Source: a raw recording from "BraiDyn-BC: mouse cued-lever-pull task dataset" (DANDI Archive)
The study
25 water-restricted, head-fixed mice were trained over 15 sessions to pull a lever with the right forelimb within 1 s of a tone and hold it for water, during wide-field cortical calcium imaging.

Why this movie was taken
One of many sessions collected to relate cortex-wide activity to movement and learning. Female VGluT1-Cre::Ai162 mouse, 141 days old, awake, training day 10. GCaMP6s in excitatory neurons reports population calcium, not single cells, through intact skull. Olfactory bulbs at top, visual cortex at bottom, left hemisphere on the left (possibly rotated or mirrored). Left panel: blue-excited fluorescence, fixed contrast. Right panel: blue minus violet dF/F against each pixel's 25th percentile in this clip, -7.0% (black) to +32.4% (white); some vessel signal may remain. Each frame averages 9 raw frames (about 0.3 s); 0 to 59.4 s; scale not recorded. Tones with successful pulls: 3.9, 14.0, 22.1 s (water 4.2, 14.2, 22.3 s). Missed tones: 33.0, 38.0, 42.8, 47.5 s. Other pulls: 9.0-10.1, 16.8-18.2, 27.7-28.7, 29.0-29.5, 51.5, 53.9-54.9, 56.0 s. Licks occur around many pulls and also after some missed tones. Load-sensor movement is highest around 38-42 s.

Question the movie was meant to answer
How, where and when does dorsal cortical activity change, if at all, around tones, pulls, licks, water and body movement?

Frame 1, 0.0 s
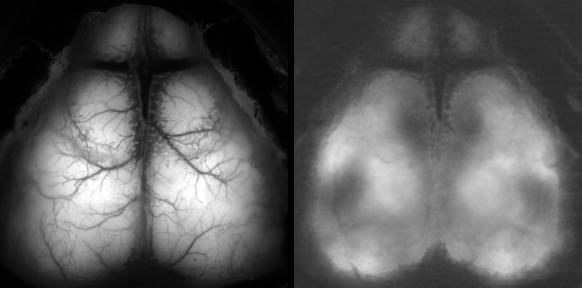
Excitatory neurons across the dorsal cortex of an awake mouse are being followed as populations: frontal motor areas behind the olfactory bulbs, limb, trunk and face somatosensory areas further back and to the side, and visual cortex at the rear. When these cells fire, calcium enters through voltage-gated channels and synaptic receptors and binds GCaMP6s, whose slow decay blurs activity over roughly a second. Each pixel pools many cell bodies and much neuropil. In other work, licking, limb movement and arousal engage broad cortical networks, so the test is whether tones, pulls and water add patterns of their own.

The cortex is already active at the start, nearly 4 s before the first tone. Signal is raised in matching patches of both hemispheres: a central pair probably in limb and trunk somatosensory cortex, an anterolateral band probably near face and mouth cortex, and posterior visual cortex. Medial frontal cortex and a lateral patch, possibly barrel cortex, sit lower, closer to their own baselines. This bilateral symmetry fits shared callosal, thalamic and neuromodulatory drive. No listed task event explains it, so posture, unlisted movement or spontaneous activity are likelier sources, with some residual blood signal possible. One frame cannot show whether the activity is rising or fading.

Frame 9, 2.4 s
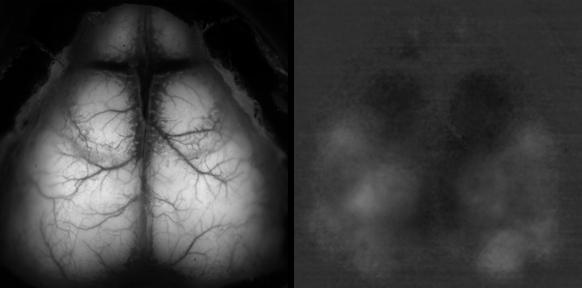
The excitatory network finishes a burst that goes with body movement rather than any task event, and falls quiet about 1.5 s before the first tone. The activity seen at the start was still building. Limb and trunk somatosensory cortex climbs to a peak near 0.9-1.2 s, while the olfactory bulb signal, raised early, has mostly faded by 1.2 s. At the peak the hemispheres diverge: the left is strongest around the medial and posterior edge of the presumed barrel patch, the right in a sharply bounded piece of posterior visual cortex. Local or one-sided sensory input is thus probably added to the shared bilateral drive.

Most of the cortex then dims within about a second, close to GCaMP6s's own decay, so firing probably dropped abruptly and widely. The last signal lingers where the peak was strongest, while frontal motor cortex dips below its reference level. The load sensor reads 1.9 times its session average in the first 2 s and 0.3 times in the next 2 s, and no licks are detected, so the end of a body movement is the likeliest cause. Residual blood signal could deepen the frontal dip.

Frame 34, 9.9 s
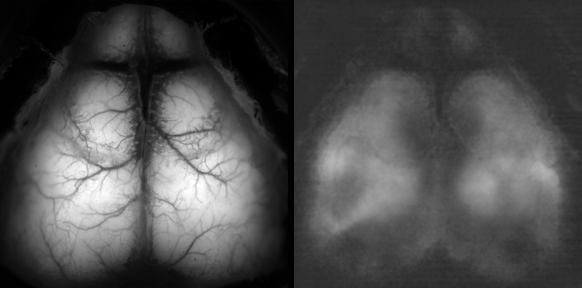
The cortex moves from deep quiet into a broad, bilateral movement-related state around the first rewarded pull, then partly re-enters it during pulls without a tone. Just before the tone, frontal and anterolateral cortex lie at or beyond the display's lower limit, probably reflecting little firing while the mouse waits. At 4.2-4.5 s, as pulling and licking begin, both hemispheres switch on together. Medial frontal cortex rises with the rest and is already falling at 4.8 s, while anterolateral frontal, presumed mouth and limb/trunk cortex stay strongly active. The midline sinus and its veins brighten at 4.5 s too; vessels lack neurons, so this part is blood or motion signal.

The response then narrows. At 7.2-7.5 s activity persists mainly in an anterolateral band and the olfactory bulbs, about 1 s after the lever is released and after spout contacts have stopped, apart from one at 7.7 s. Jaw or tongue movement off the spout, or sniffing, could sustain it. By 8.4 s that band has faded and the posterior visual rim is active instead, with no listed cause.

At 9.3-9.9 s, during unrewarded pulls with licking, a weaker version of the first response returns, again with a brief venous signal. Tone and water are therefore not required for it; pulling, licking or general arousal could drive it. Its bilateral spread argues against right-forelimb control alone.

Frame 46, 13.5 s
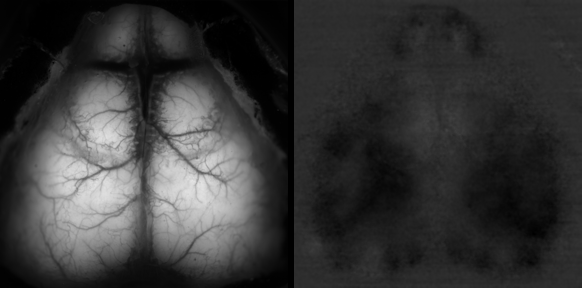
The cortex leaves the pull-related state in stages and returns to quiet before the second tone. Frontal motor cortex fades first, by 10.5 s, just after the unrewarded pulls end. Presumed limb/trunk cortex and the posterior edge of the left barrel patch stay active, while the olfactory bulbs rise, perhaps with sniffing. At 10.8-11.1 s matching foci appear just anterior to the barrel patches, possibly in mouth or forelimb cortex. Licking has stopped by then, so sensory feedback or further small movements probably outlast the pulls.

Most of this activity is gone by 11.7 s, a fall steep enough that firing probably stopped abruptly rather than tailing off. Small bilateral patches in medial frontal and posterior visual cortex then stand out. They do not keep step: the visual pair is strongest at 12.0 and 12.6 s, while the frontal pair fades at 12.0 s and recovers by 12.9-13.2 s, with somatosensory cortex low. In other mouse studies, medial and somatomotor networks often alternate at rest. Both patches have faded by 13.5 s, so they show no steady build-up toward the tone at 14.0 s.

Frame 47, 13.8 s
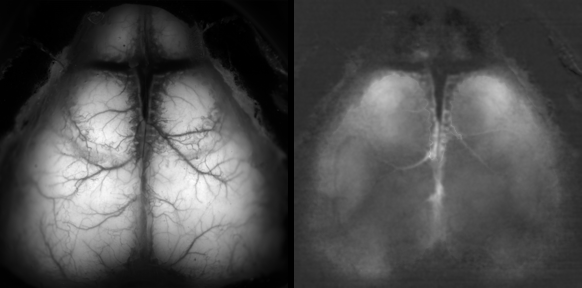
The cortex leaves its quiet state abruptly, with anterolateral frontal cortex in both hemispheres leading within about 0.3 s. The strongest signal is in the frontal territory already engaged around the first rewarded pull, which in other mice contains a face/mouth motor field active during licking and forelimb pulling [PMC10255067]. Lateral, presumed face cortex and a left posterior visual patch rise less; medial frontal and limb/trunk cortex rise only modestly, and the olfactory bulbs stay low.

The averaging window ends close to the 14.0 s tone and the 14.1 s pull, leaving little time for an evoked rise given slow GCaMP6s kinetics. Activity probably began just before the tone, through small movement, arousal or anticipation, though timing error could hide a tone contribution.

The midline sinus and its draining veins also brighten sharply, as they did at 4.5 and 9.3 s. Vessels lack neurons, and blood absorbs the exciting light, so brightening in the raw fluorescence means the veins probably hold less blood for a moment, not more. In other mice, haemoglobin in veins beside the sagittal sinus drops early at the onset of locomotion, possibly because rising intracranial pressure squeezes them [PMC11931294]. This may inflate the general rise, but hardly explains the paired frontal foci.

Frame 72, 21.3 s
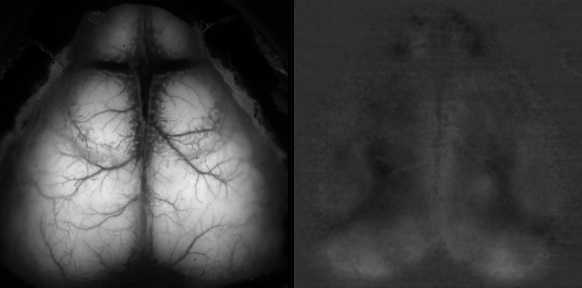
The second rewarded trial drives the cortex through much the same sequence as the first. Excitatory activity spreads from anterolateral frontal cortex into presumed mouth and limb/trunk cortex of both hemispheres by 15.0 s, while medial frontal cortex, raised at first, and the barrel patches fall low. Action, licking and sensory feedback overlap here, so none can be singled out.

From 15.3 s a focus just anteromedial to the right barrel patch, probably forelimb or mouth cortex, is strongest. The lever is still held until 16.4 s, and the focus returns at 17.7-18.3 s during the unrewarded pull. It lacks an equal left partner, so posture or left-paw input may contribute. Limb/trunk signal falls by 17.4 s, then is renewed to about two-thirds of its earlier height at 18.3 s, so the second pull does re-engage the network. The anterolateral band outlasts it, standing nearly alone at 19.2-19.8 s, about 1 s after lever release. No spout contact is detected after 17.7 s, so it marks off-spout mouth movement or something else that follows pulling.

By 20.1-20.4 s firing has largely subsided, leaving faint medial frontal patches. At 20.7-21.0 s medial and then wider frontal cortex and the barrel patches rise moderately with no listed event, and collapse again by 21.3 s, when posterior visual cortex rises weakly on both sides. This brief frontal activity is not a steady preparation for the 22.1 s tone.

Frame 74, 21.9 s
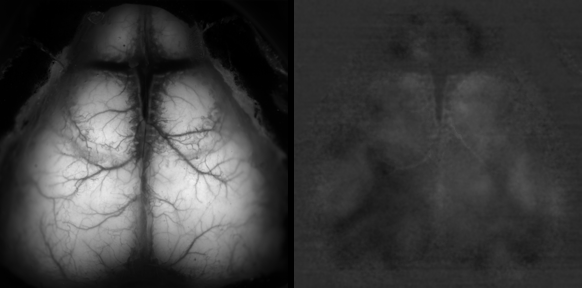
The cortex shifts weakly from a posterior visual pattern to a frontal and lateral one just before the third tone. At 21.6 s both patterns coexist: visual cortex is still raised, while medial frontal motor cortex and a lateral sensory patch rise on both sides, more strongly on the right. The lateral territory is probably barrel cortex, so whisking or a small facial movement could be involved.

By 21.9 s the visual signal is gone and the frontal rise persists. That loss is fast for GCaMP6s, so blood signal may exaggerate it; the faint outlines of draining veins also suggest residual vessel signal.

This is a second, weaker return of the frontal and lateral activity seen at 21.0 s. It precedes the 22.1 s tone but is much weaker and more medial than at 13.8 s, so spontaneous fluctuation or arousal is as likely as anticipation.

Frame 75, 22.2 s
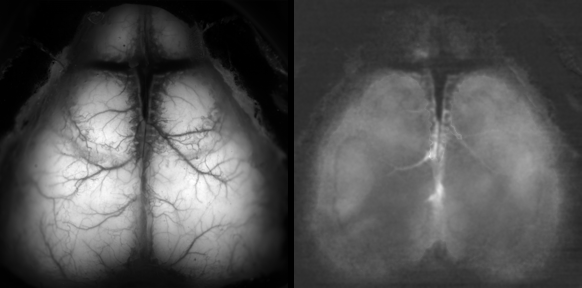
Excitatory neurons across both hemispheres switch rapidly from the weak pre-tone state into broad activation as the third tone, pull and water arrive. Frontal cortex, medial as well as anterolateral, and the presumed barrel patches rise together, and the left barrel patch shows as a distinct oval. Medial limb/trunk and much of posterior cortex rise less, and the olfactory bulbs change little.

The frontal rise is broader and weaker than at 13.8 s. The barrel patches also rose this much just after the second tone, and at 9.3 s with no tone, before falling behind their neighbours. Their early share therefore fits whisking or facial movement at the start of action better than a response spreading from auditory cortex. Tone and movement fall too close together here to separate.

The midline sinus and its veins flash again, as at 4.5, 9.3 and 13.8 s. Recurrence at the start of pull-and-lick bouts favours a repeatable squeeze on the veins as the mouse acts. That signal is not neuronal and may inflate the cortex-wide rise, but explains the paired lateral patches less well.

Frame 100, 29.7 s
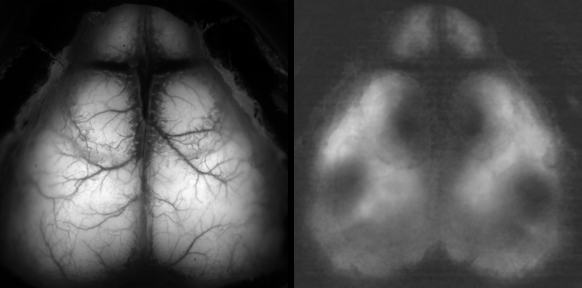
Excitatory neurons complete the third rewarded response, fall nearly silent, then re-enter the same network during self-initiated pulls. By 23.4 s the early barrel-patch activity has given way to limb/trunk cortex and small foci anterior to those patches on both sides. The venous flash has mostly gone while this pattern persists, so the vessel signal does not explain it.

The lever stays pulled until 25.5 s, and limb/trunk cortex holds a plateau through most of it, consistent with sustained feedback from the held posture. At 25.5-25.8 s the right focus beside the barrel patch dominates, as it did during the second trial's long pull; its recurrence suggests a repeated posture or paw movement. The anterolateral band is strongest at 26.1-26.7 s, after release and after the last lick (25.2 s), as it was after the earlier pulls.

At 27.3 s most cortex sits near the display floor, only 0.4 s before pulling, so no sustained preparatory build-up is evident. A broad rise with a small venous flash comes at 27.9 s as pulling and licking start, and limb/trunk cortex and lateral foci return by 28.5 s. Just after the second bout, at 29.7 s, the anterolateral band leads and the bulbs rise, while medial frontal cortex and the barrel patches stay low. This strengthens the case for movement, licking or arousal over tone or water as the main driver.

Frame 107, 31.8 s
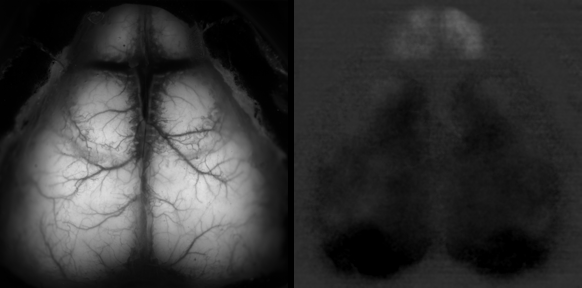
Excitatory neurons leave the pull-related state from back to front, and almost the whole dorsal cortex is quiet 1.2 s before the next tone, which the mouse will miss. The network holds until 30.0 s, about half a second after the last pull. Visual cortex then falls first, limb/trunk cortex follows by 30.6 s, and the anterolateral band lasts longest before mostly fading by 31.2 s. This is unlike the end of the first unrewarded pulls, when frontal cortex faded first, but like the band left after the long pulls. The lick sensor is silent after 29.0 s, so chewing, swallowing or other mouth movement off the spout could sustain it, not licking at the spout.

Weak paired medial frontal patches appear at 31.2-31.5 s, as in earlier lulls, then vanish. By 31.8 s visual cortex on both sides lies at the display floor, suggesting shared loss of drive, perhaps with lower arousal; the abrupt final drop may include blood signal. The olfactory bulbs stay raised, especially the right, so they are partly uncoupled from cortex, perhaps through sniffing. Similar quiet preceded rewarded tones, so it alone does not predict a miss.

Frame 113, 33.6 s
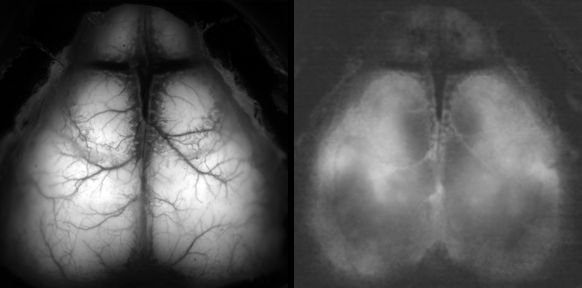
Excitatory neurons launch a cortex-wide response after a tone the mouse misses: no pull or water follows, but the mouse licks from 33.4 s. Before it, firing stays low: medial frontal patches flicker at 32.4 s, weaker frontal and right lateral signal follows, and visual cortex remains at the display floor.

At 33.0 s, about when the tone sounds, two pairs of foci appear: medial frontal, and at the lateral edge of cortex. The lateral pair lies at or just ahead of the presumed barrel patches, whereas auditory cortex lies behind and lateral to barrel cortex. It is thus more probably face or whisker cortex, joined to frontal motor areas by a whisker or facial movement. In other mice, pure tones themselves evoke brief whisker movements [PMC13326863]. By 33.6 s anterolateral frontal, presumed mouth and limb cortex are strongly active, more so on the left, and visual cortex has recovered. Medial frontal cortex led: it peaked by 33.3 s and is already lower.

The venous flash recurs at 33.3 s, as licking starts and without a pull; licking or bracing could cause it and inflate the rise. The tone can thus engage this network, but probably through the licking and body movement it triggers.

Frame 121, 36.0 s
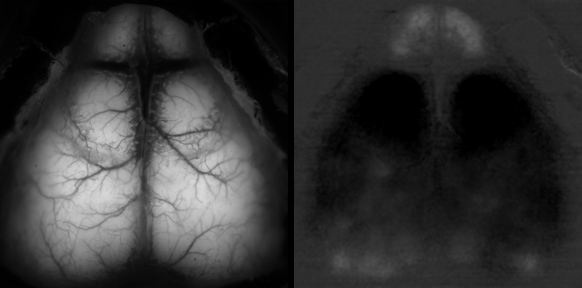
Excitatory neurons carry the missed-tone response through to a full somatosensory peak, then shut down from front to back. Activity shifts from anterolateral frontal cortex into presumed limb/trunk cortex of both hemispheres, peaking near 34.5 s with a left focus beside the barrel patch at the display ceiling. With no pull listed, this probably reflects licking (33.4-34.3 s) and the postural movement around it; an incomplete right-paw attempt is also possible, though the mirror uncertainty weakens the right-paw reading.

Frontal cortex dims by 34.8 s and the front of its anterolateral band has gone by 35.1 s, while the lateral, presumed mouth end falls with limb/trunk cortex over the next half second. After pulls, rewarded or not, that band instead outlasted the rest, even with no spout contact. Its absence here links the lingering band to having pulled rather than to water.

The venous flash has also gone by 34.5 s, before the neuronal pattern fades. By 36.0 s frontal cortex lies at the display floor. Firing has probably dropped sharply, but delayed blood inflow, imperfectly corrected, may deepen this dip. Small posterior visual foci and the olfactory bulbs remain raised, perhaps with sniffing, so the quiet is not uniform.

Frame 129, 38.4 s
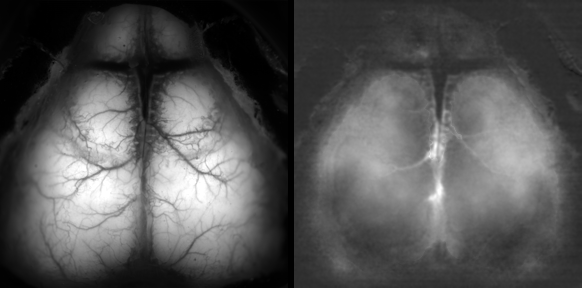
Excitatory neurons stay quiet after the first missed tone, flicker briefly before the second, and begin a new cortex-wide response as it sounds. The frontal dip partly lifts within 0.3 s, and the olfactory bulb signal fades by 36.9 s, so any sniffing-related drive has probably ended. Visual cortex then sinks on both sides.

At 37.5 s, before the 38.0 s tone, paired medial frontal and lateral foci emerge while visual cortex stays low. The same pairing appeared around the 33.0 s tone, so it does not need a sound; whisker or facial movement, or rising arousal, fits. At 37.8 s the pair has faded almost to the floor, so it is a separate flicker and not the foot of the response.

At 38.1-38.4 s activation spreads through frontal and lateral, presumed face/whisker cortex. Medial frontal cortex rises as early as any region but stays lower, and visual cortex recovers late. Licking begins at 38.4 s, and the load sensor reads 2.3 times its average over the next 4 s. The venous flash returns with them, as at the start of each earlier pull-and-lick bout. It probably inflates the broad rise, and a tone contribution cannot be separated from movement and licking.

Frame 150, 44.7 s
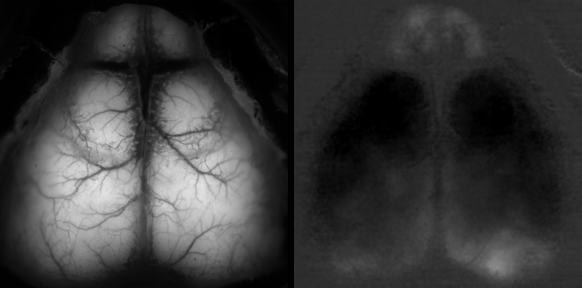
Excitatory neurons drive limb/trunk cortex as hard as in the opening burst during the period of vigorous body movement, quieten, and respond again before the third missed tone. By 39.6 s this presumed somatosensory cortex is at the display ceiling in both hemispheres, consistent with postural feedback from the body, while medial frontal cortex and the barrel patches stay lower. The venous flash has already gone, and the veins turn darker than cortex by 40.5 s, so vessel brightening cannot explain this peak. Frontal cortex dims by 40.5 s as the olfactory bulbs strengthen, perhaps with sniffing. Visual cortex peaks last, at 40.8 s, and by 41.7 s frontal cortex is at the floor.

At 42.0 s a new broad rise begins with a short lick bout (41.9-42.2 s) and another venous flash, about 0.8 s before the 42.8 s tone. Limb/trunk cortex climbs to 42.9 s, after frontal cortex has passed its peak. No licks follow this tone, and by 43.8 s frontal cortex is at the display floor, whereas it was strongly active soon after the 33.0 and 38.0 s tones. A tone without action therefore does not restart this network, though it may have come too soon after the previous response; delayed blood signal may deepen the dip. By 44.4-44.7 s a right posterior visual focus emerges alone, probably spontaneous or visually driven.

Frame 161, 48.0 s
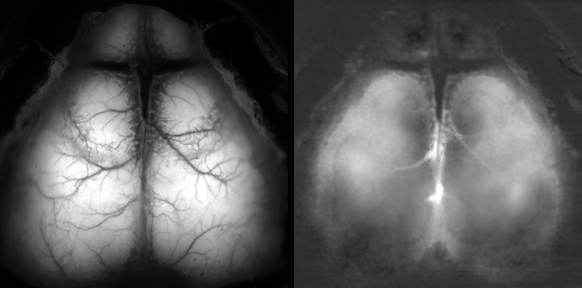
Excitatory neurons produce a brief burst with no listed trigger, fall quiet, then respond far more strongly after the fourth missed tone. At 45.3 s the posterior visual focus is fading while the rest of cortex stays low. By 45.9 s frontal and lateral, presumed face/whisker cortex has risen on both sides. No lick is detected, body movement is low and the veins stay dark. A broad rise therefore does not need the venous flash; whisking or an arousal fluctuation is likely. Signal is already falling at 46.2 s and mostly gone by 46.8 s.

At 47.1 s, before the 47.5 s tone, frontal and lateral pairs stand out, much as at 37.5 s; by 47.4 s they have weakened and visual cortex has sunk to the display floor. From 47.7 s anterolateral frontal cortex jumps to full strength, and by 48.0 s lateral cortex joins with foci near both barrel patches. Medial frontal cortex rises with it but less, and posterior visual cortex follows late.

The venous flash returns at 47.7-48.0 s, just as licking begins (48.2 s). It has now accompanied every new lick bout from quiet, with or without a tone or pull, and was absent from the 45.9 s burst without licks. Licking, or the bracing that goes with it, is thus a better explanation than tone or pull. It inflates the rise, but hardly explains the paired lateral foci.

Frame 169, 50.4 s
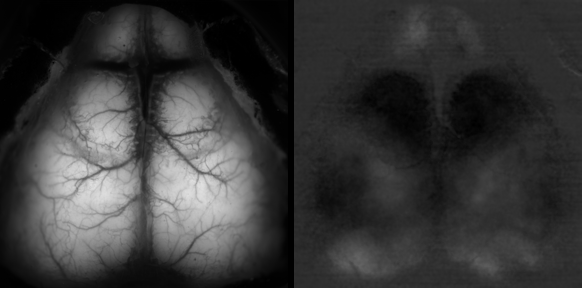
Excitatory neurons carry the fourth missed-tone response through the same front-to-back sequence as the first, then shut down within about a second. At 48.3 s anterolateral frontal and lateral, presumed face cortex are strongly active, and visual cortex has recovered. By 48.9-49.2 s the peak has moved into presumed limb/trunk cortex on both sides, leaving the barrel patches as low ovals and frontal cortex dimming. This peak comes about 1.7 s after the tone and 1 s after licking begins, close to the delays after the 33.0 and 38.0 s tones. Licking (48.2-48.6 s) with a stereotyped postural reaction and body feedback is likely, although no pull is listed.

The venous flash is gone by 48.9 s, so it does not account for the somatosensory peak. The olfactory bulbs rise as frontal cortex falls, perhaps with sniffing, and fade by 50.4 s. The collapse between 49.5 and 50.1 s outpaces typical GCaMP6s decay, so delayed blood inflow probably deepens the frontal floor. Paired posterior visual patches outlast it, weakening by 50.4 s.

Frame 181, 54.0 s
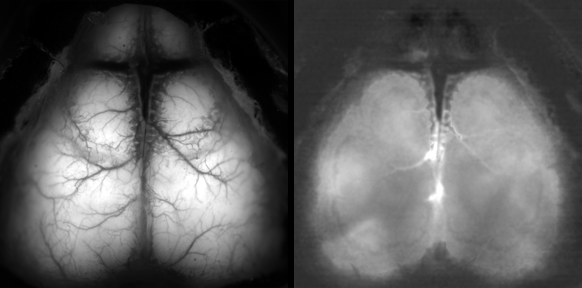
Excitatory neurons respond only weakly to a single pull without licking, then enter a distinct, strongly patterned state before the next pull. After frontal and lateral cortex sink further at 51.0 s, medial frontal and midline cortex rise first, at 51.3 s; limb/trunk cortex and foci beside the barrel patches rise modestly at 51.6 s, around the 51.5 s pull. Most has fallen by 52.2 s. A pull without licking therefore need not recruit the full network.

From 53.1 s, about 0.8 s before the 53.9 s pull, medial frontal motor cortex switches on more strongly than around any tone, with a midline strip, probably reaching retrosplenial cortex, while limb/trunk cortex stays low. The presumed left barrel patch is brightest, the right weaker. One-sided whisker contact with whisking, or rising arousal, fits this pattern; pull preparation may contribute. The veins are still dark, so blood signal does not explain it.

By 54.0 s activation is broad and the venous flash returns as pulling starts, shortly before licking (54.4 s), inflating the rise. No tone is near, which again favours licking or bracing as its source. The olfactory bulbs stay low.

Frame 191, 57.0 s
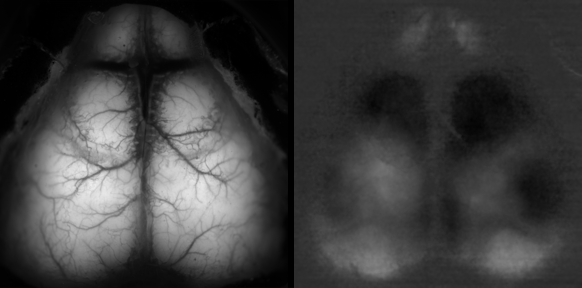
Excitatory neurons carry the response around the 53.9-54.9 s pulling and licking from frontal into somatosensory cortex, with no tone or water. By 54.6 s anterolateral frontal cortex, presumed limb/trunk cortex and foci at the front edge of the barrel patches are strongly active on both sides. The barrel patches themselves have become low ovals, so any whisking drive before the pull was brief. This pattern survives the loss of most of the venous flash by 54.9 s.

Frontal cortex falls by 55.5 s as the olfactory bulbs rise, perhaps with sniffing. The 56.0 s pull, like the one at 51.5 s, comes without licking; it does not rekindle frontal cortex or the venous flash. Limb/trunk activity persists to 56.4 s, outlasting most of the missed-tone responses; paw feedback from that pull may sustain it.

By 57.0 s most cortex has collapsed, with frontal cortex and the right barrel patch near the display floor. Firing probably dropped widely, but the fall outpaces typical GCaMP6s decay, so blood signal may deepen it. Posterior visual cortex and weak limb/trunk signal remain.

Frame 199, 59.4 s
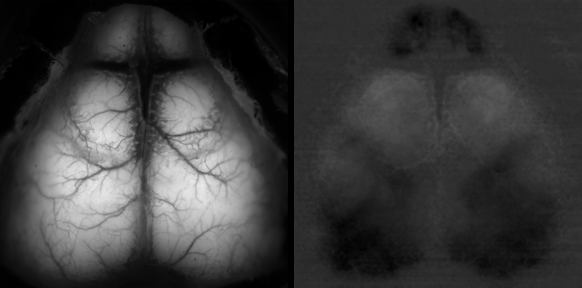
Excitatory neurons finish shutting down after the last pull, then re-form the paired frontal and lateral pattern with no listed event. Frontal cortex reaches the display floor at 57.3 s while limb/trunk and visual cortex linger. By 57.6-57.9 s the deep frontal dip has partly lifted as the rear falls. Blood inflow trailing the front-to-back activity could explain this order. Firing is probably low nearly everywhere by 58.2 s, and the olfactory bulbs have fallen too, perhaps as sniffing-related drive ends.

At 58.5 s medial frontal cortex and a midline strip, probably retrosplenial, rise weakly. By 58.8-59.1 s distinct medial frontal foci and lateral, presumed whisker/face patches are active on both sides, while visual cortex sinks. The same pairing, in nearly the same places, appeared around 33.0, 37.5 and 47.1 s, so its return without a tone, lick or much body movement favours whisking or changing arousal over an auditory response. Here the lateral patches fade by 59.4 s, leaving diffuse frontal signal without a strong venous flash. The pairing also faded at 37.8 and 47.4 s, so it need not launch the broad response, though the clip ends too soon to exclude a later one.

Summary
Excitatory neurons of the dorsal cortex switch repeatedly between quiet and broad, bilateral activity, as populations read through GCaMP6s. The network is already active at 0.0 s during body movement, peaks near 1 s and falls quiet before the first tone. Around rewarded pulls (4.2, 13.8, 22.2 s onward), frontal cortex leads and presumed mouth and limb/trunk somatosensory cortex follow. An anterolateral band stands out about 1 s after the lever is released (7.2, 19.5, 26.4, 30.3 s), when few or no licks are detected. Pulls with licking but no tone re-engage the network (9.6, 28.5, 54.6 s); pulls without licks at 51.5 and 56.0 s do so weakly or not at all.

Missed tones at 33.0, 38.0 and 47.5 s are followed within 0.4-0.7 s by licking and accompany frontal-to-somatosensory sequences. The 42.8 s tone has no licks after it and is followed by decline; a separate response with licks had begun at 42.0 s. Between responses much of cortex falls near or below its reference, although visual cortex, medial frontal cortex and the bulbs can vary separately. Movement, licking, sensory feedback and arousal probably drive most of this, with blood signal exaggerating some rises and dips.

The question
The movie answers this partly. Activity changes strongly with body movement: in 2 s bins, limb/trunk signal follows the load sensor closely (correlation about 0.9). Frontal and lateral cortex lead (13.8, 22.2, 47.7-48.0 s), medial frontal cortex peaking early and low, and limb/trunk cortex peaks about 1.5 s after three missed tones (34.5, 39.3-39.6, 48.9-49.2 s). Each such response comes with a lick bout, so a missed lever pull is not a missed action. A rest recording of the same mouse shows similar frontal-to-somatosensory sequences during movement without tones or licks. Tone, pull, water and licking still overlap in rewarded trials, and 0.3 s averaging plus slow GCaMP6s blurs their order. The rise at 13.8 s begins near or before its tone; those at 21.0, 37.5 and 47.1 s are brief and fade. Three rewarded and four missed trials cannot establish learning or outcome effects.

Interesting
Medial frontal and lateral foci appear together at 33.0, 37.5, 47.1 and 58.8-59.1 s, with visual cortex low. Only the first runs straight into a broad response; the next two fade before it. Their position, at or ahead of the barrel patches, argues against auditory cortex. They could mark whisking or an arousal transition. Confidence is high for the pattern, low for the cause. Whisker and pupil video, then whisker trimming, would test this.

The midline sinus and draining veins brighten briefly at 4.5, 9.3, 13.8-14.1, 22.2, 27.9, 33.3, 38.4, 42.0, 48.0 and 54.0 s, within about half a second of a new lick bout each time. The 45.9 s burst, the pulls without licks and movement bouts in the rest recording lack it. Less blood in the veins would brighten them, and draining veins do lose haemoglobin at movement onset in other mice [PMC11931294]. A non-neuronal source is very likely and the link to licking strong, the mechanism uncertain. Violet-channel traces, intracranial pressure recording and GFP-only mice would test it.

The olfactory bulbs rise as frontal cortex falls (40.2, 49.5, 56.1 s) and stay raised in quiet cortex at 31.8 s. Sniffing may drive them separately, though they also rise with body movement and blood signal could contribute. Confidence is moderate for the dissociation, low for sniffing; respiration recording and naris occlusion would test it.

